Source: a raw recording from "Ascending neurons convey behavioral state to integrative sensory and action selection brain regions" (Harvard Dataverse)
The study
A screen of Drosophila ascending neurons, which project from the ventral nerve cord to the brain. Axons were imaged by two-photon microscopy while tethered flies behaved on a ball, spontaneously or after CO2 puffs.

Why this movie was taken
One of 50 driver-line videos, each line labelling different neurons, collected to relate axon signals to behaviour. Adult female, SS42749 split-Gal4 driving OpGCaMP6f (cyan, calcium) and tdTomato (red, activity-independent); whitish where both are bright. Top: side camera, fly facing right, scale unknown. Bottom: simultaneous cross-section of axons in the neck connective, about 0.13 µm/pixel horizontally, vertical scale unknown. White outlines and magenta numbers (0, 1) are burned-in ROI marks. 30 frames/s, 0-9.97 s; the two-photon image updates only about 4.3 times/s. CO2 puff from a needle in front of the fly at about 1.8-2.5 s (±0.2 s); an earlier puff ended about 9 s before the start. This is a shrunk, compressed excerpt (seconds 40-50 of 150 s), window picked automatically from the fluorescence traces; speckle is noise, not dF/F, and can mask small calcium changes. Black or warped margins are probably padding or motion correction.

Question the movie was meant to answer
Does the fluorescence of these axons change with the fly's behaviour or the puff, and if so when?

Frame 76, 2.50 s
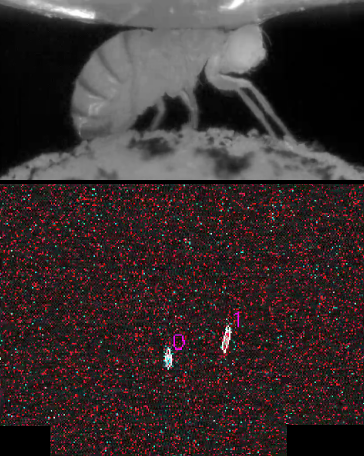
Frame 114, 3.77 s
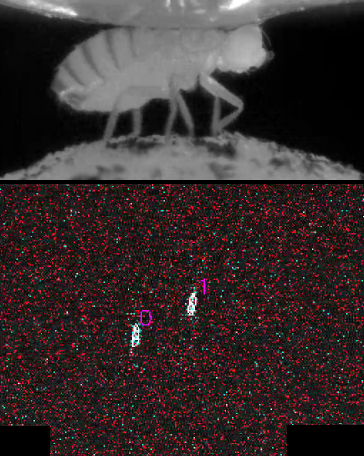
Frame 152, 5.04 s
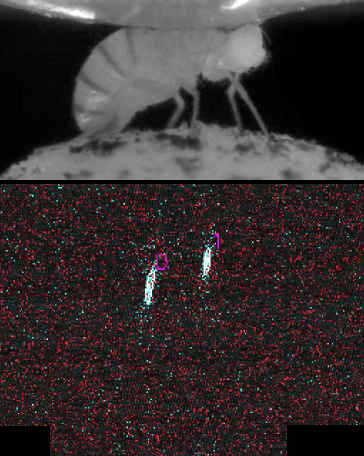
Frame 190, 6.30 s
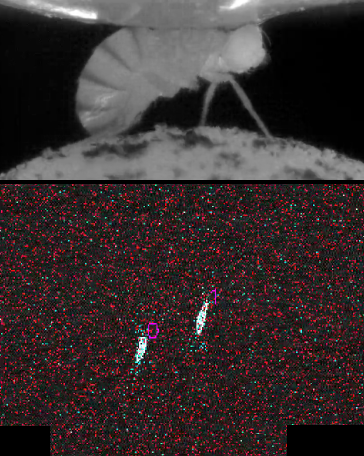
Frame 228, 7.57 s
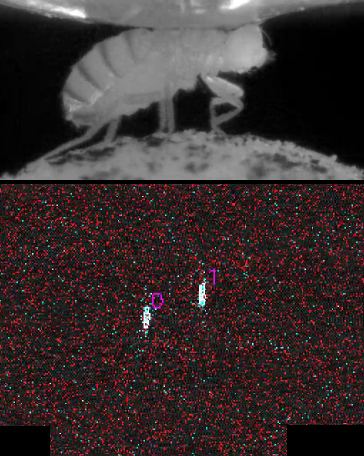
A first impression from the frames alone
Calcium may follow abdominal curling against the ball with a lag of a few tenths of a second. Seen: the abdomen curls more steeply at about 2.1-2.3 s and axon 0 brightens at 2.40 s. The abdomen is off the ball by 3.33 s and OpGCaMP6f dips at 3.80-3.97 s. It curls back by 4.20 s and the signal climbs to plateau by 4.3-4.5 s. The abdomen stays deeply rounded through the plateau, is clear of the ball by 7.37 s, and the signal declines from 7.77 s. Both lifts are therefore followed by weaker signal about 0.4-0.5 s later, and both curls by stronger signal. The notes ruled out a low abdomen as sufficient, because the abdomen was also low before the puff, but it was then longer and less rounded. Inference: the cells may carry abdominal flexion, pressing force or stretch feedback. Counter-evidence: OpGCaMP6f was still strong at 3.33-3.57 s with the abdomen up, and the 3.80 s dip coincides with a tissue displacement that could lower the signal through focus.

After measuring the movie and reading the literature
Neck axon signal tracks activity, not proven abdomen curl
In one bout of one puffed fly, two nerve fibres to the brain brighten while the legs move and the abdomen bends, and this single bout cannot show that the abdomen, rather than the general activity, is what they report.

What this movie cannot do comes first. It holds one bout of one fly with two axons; no second SS42749 movie, passive bending or immobilised abdomen is available, and I did not test whether movement adds to posture. So cause is untested.

Seen: the fly rests, is puffed at about 1.8-2.5 s, moves until 8.4 s and stops. Its abdomen bends from 2.03 s, leaves the ball at 3.17-4.07 s, curls again and lifts slightly at 7.4-7.7 s. Cyan pixels outside the outlines rise about seven-fold, from 2.40 s in axon 0 and 3.33 s in axon 1, peak at 5.2-5.4 s and decay to baseline.

The first reader's order of events is partly there. The second curl precedes a rise in 2 of 2 axons, the first in 1 of 2, and a lower signal follows each of 2 lifts. But 2 of 2 axons brighten as the abdomen first leaves the ball. The 3.80 s dip comes with tissue shift and red loss, and the later decline starts at 5.90 s, before the second lift. Drops at 5.90 and 6.37 s have no lift, and at the same chord angle signal is about a third lower at 7.07 s than at 5.20 s. Motion does not explain all: axon 1 falls at 3.57 s before the shift, and axon 0 stays low at 6.60 s.

Chord angle correlates with signal at r=0.84, better than movement (up to 0.75 after choosing kernel and lag), but mixes lift with curl; other posture measures do worse and ball contact gives -0.03. Posture added to movement does no better than time-shifted posture (p=0.43, 0.61); planted signals were found 8/8 times under easy noise. This is failure to distinguish, not disproof. Leg motion itself needs a 1.1 s lag within the bout, which counts against a simple leg account.

The excerpt could produce the correlation: it was chosen from fluorescence traces, so it favours one bright bout in which everything changes together. At 4.3 frames/s, a 0.4 s lag is under two samples. Compression, display contrast and outlines limit intensity; a single plane allows focus loss.

Among 4 other lines, different neurons, curl and signal clearly co-occur in 1: SS29579, called walk ANs in the paper. There posture also beat leg motion, so this warns of confounding without settling it.

The nearest paper is the source, PMC10076225: most ascending neurons encode self-motion, joint angles do not explain them, and no abdominal-curl result was found. Verdict: bout-linked rise confirmed in 2 of 2 axons; abdominal coding not supported; ordinary active-state signal likeliest (65%, inferred).

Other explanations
1) Abdominal flexion or stretch feedback (about 13%). For: chord angle r=0.84; peak while curled with quiet legs; 2 of 2 curls followed by a rise in axon 0. Against: rise in 2 of 2 axons while lifting off; drops at 5.90 and 6.37 s with no lift; about a third lower (40% and 30%) at the same angle; no gain over shifted posture.
2) Pressing force or ball contact (about 2%). Against: contact throughout 1.9 s of rest with baseline signal; minus-gap r=-0.03; rise as contact is lost.
3) Puff response with slow decay (about 12%). For: axon 0 starts at 2.40 s, inside the puff window. Against: peak about 3 s after puff end; axon 1 at 3.33 s. May contribute.
4) Whole rise is motion or focus (about 5%). Against: green/red in the window goes from 1.02 to 1.74 and 0.79 to 1.47 at plateau, for seconds; red there is display-mixed, so only indicative.
Individual dips at 3.80, 6.37 and 8.00 s: motion/focus at least contributes (about 65%). Against that: at 6.60 s axon 0 is still low (63) with normal outline (148 px) and red (106), and axon 1 had already fallen at 3.57 s.

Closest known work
Nearest: PMC10076225 (opened, passages), the same dataset: ascending neurons follow behavioural states, with regressors convolved with a decay kernel. Left over: a specific abdominal-curl claim, which I did not find there and which this movie does not support.
PMC6197219 (opened, passages): moonwalker ascending neurons active when flies extend all six legs and push down on the ball. Same: ascending signal tied to pushing. Differs: other cells, abdomen not the variable.
PMC10495430 (opened, passages): 'abdomen bending' as a behavioural state in brain-wide imaging; most neurons follow running with a small lag. Differs: brain, not identified ascending axons.
PMC12222017 (opened, passages): connectome; input to female-dimorphic ANs concentrated in the abdominal region. Differs: anatomy only; no SS42749 hit.

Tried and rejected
Intensity inside the outlines: few pixels and saturating, so cyan pixels outside were counted. Posterior edge: corrupted by hindlegs at places, median-filtered. Circle radius: unstable in the lift (36-51). Chord angle: usable but mixes lift with curl. Best-lag search in a check returned NaN for all frames, redone in a check. Active-epoch best lags: 0.2 s chord angle, -1.0 s posterior edge (at the edge of the search), 1.1 s leg motion; no consistent 0.4-0.5 s lag. Other lines, against either simple rule: signal vs leg motion 0.09 (SS36118), -0.01 (SS41815), 0.69 (SS41605), 0.62 (SS29579); signal vs chord angle 0.07, -0.09, -0.71, -0.13 (cruder measures). Not run: reverse regression, autocorrelated-noise control.

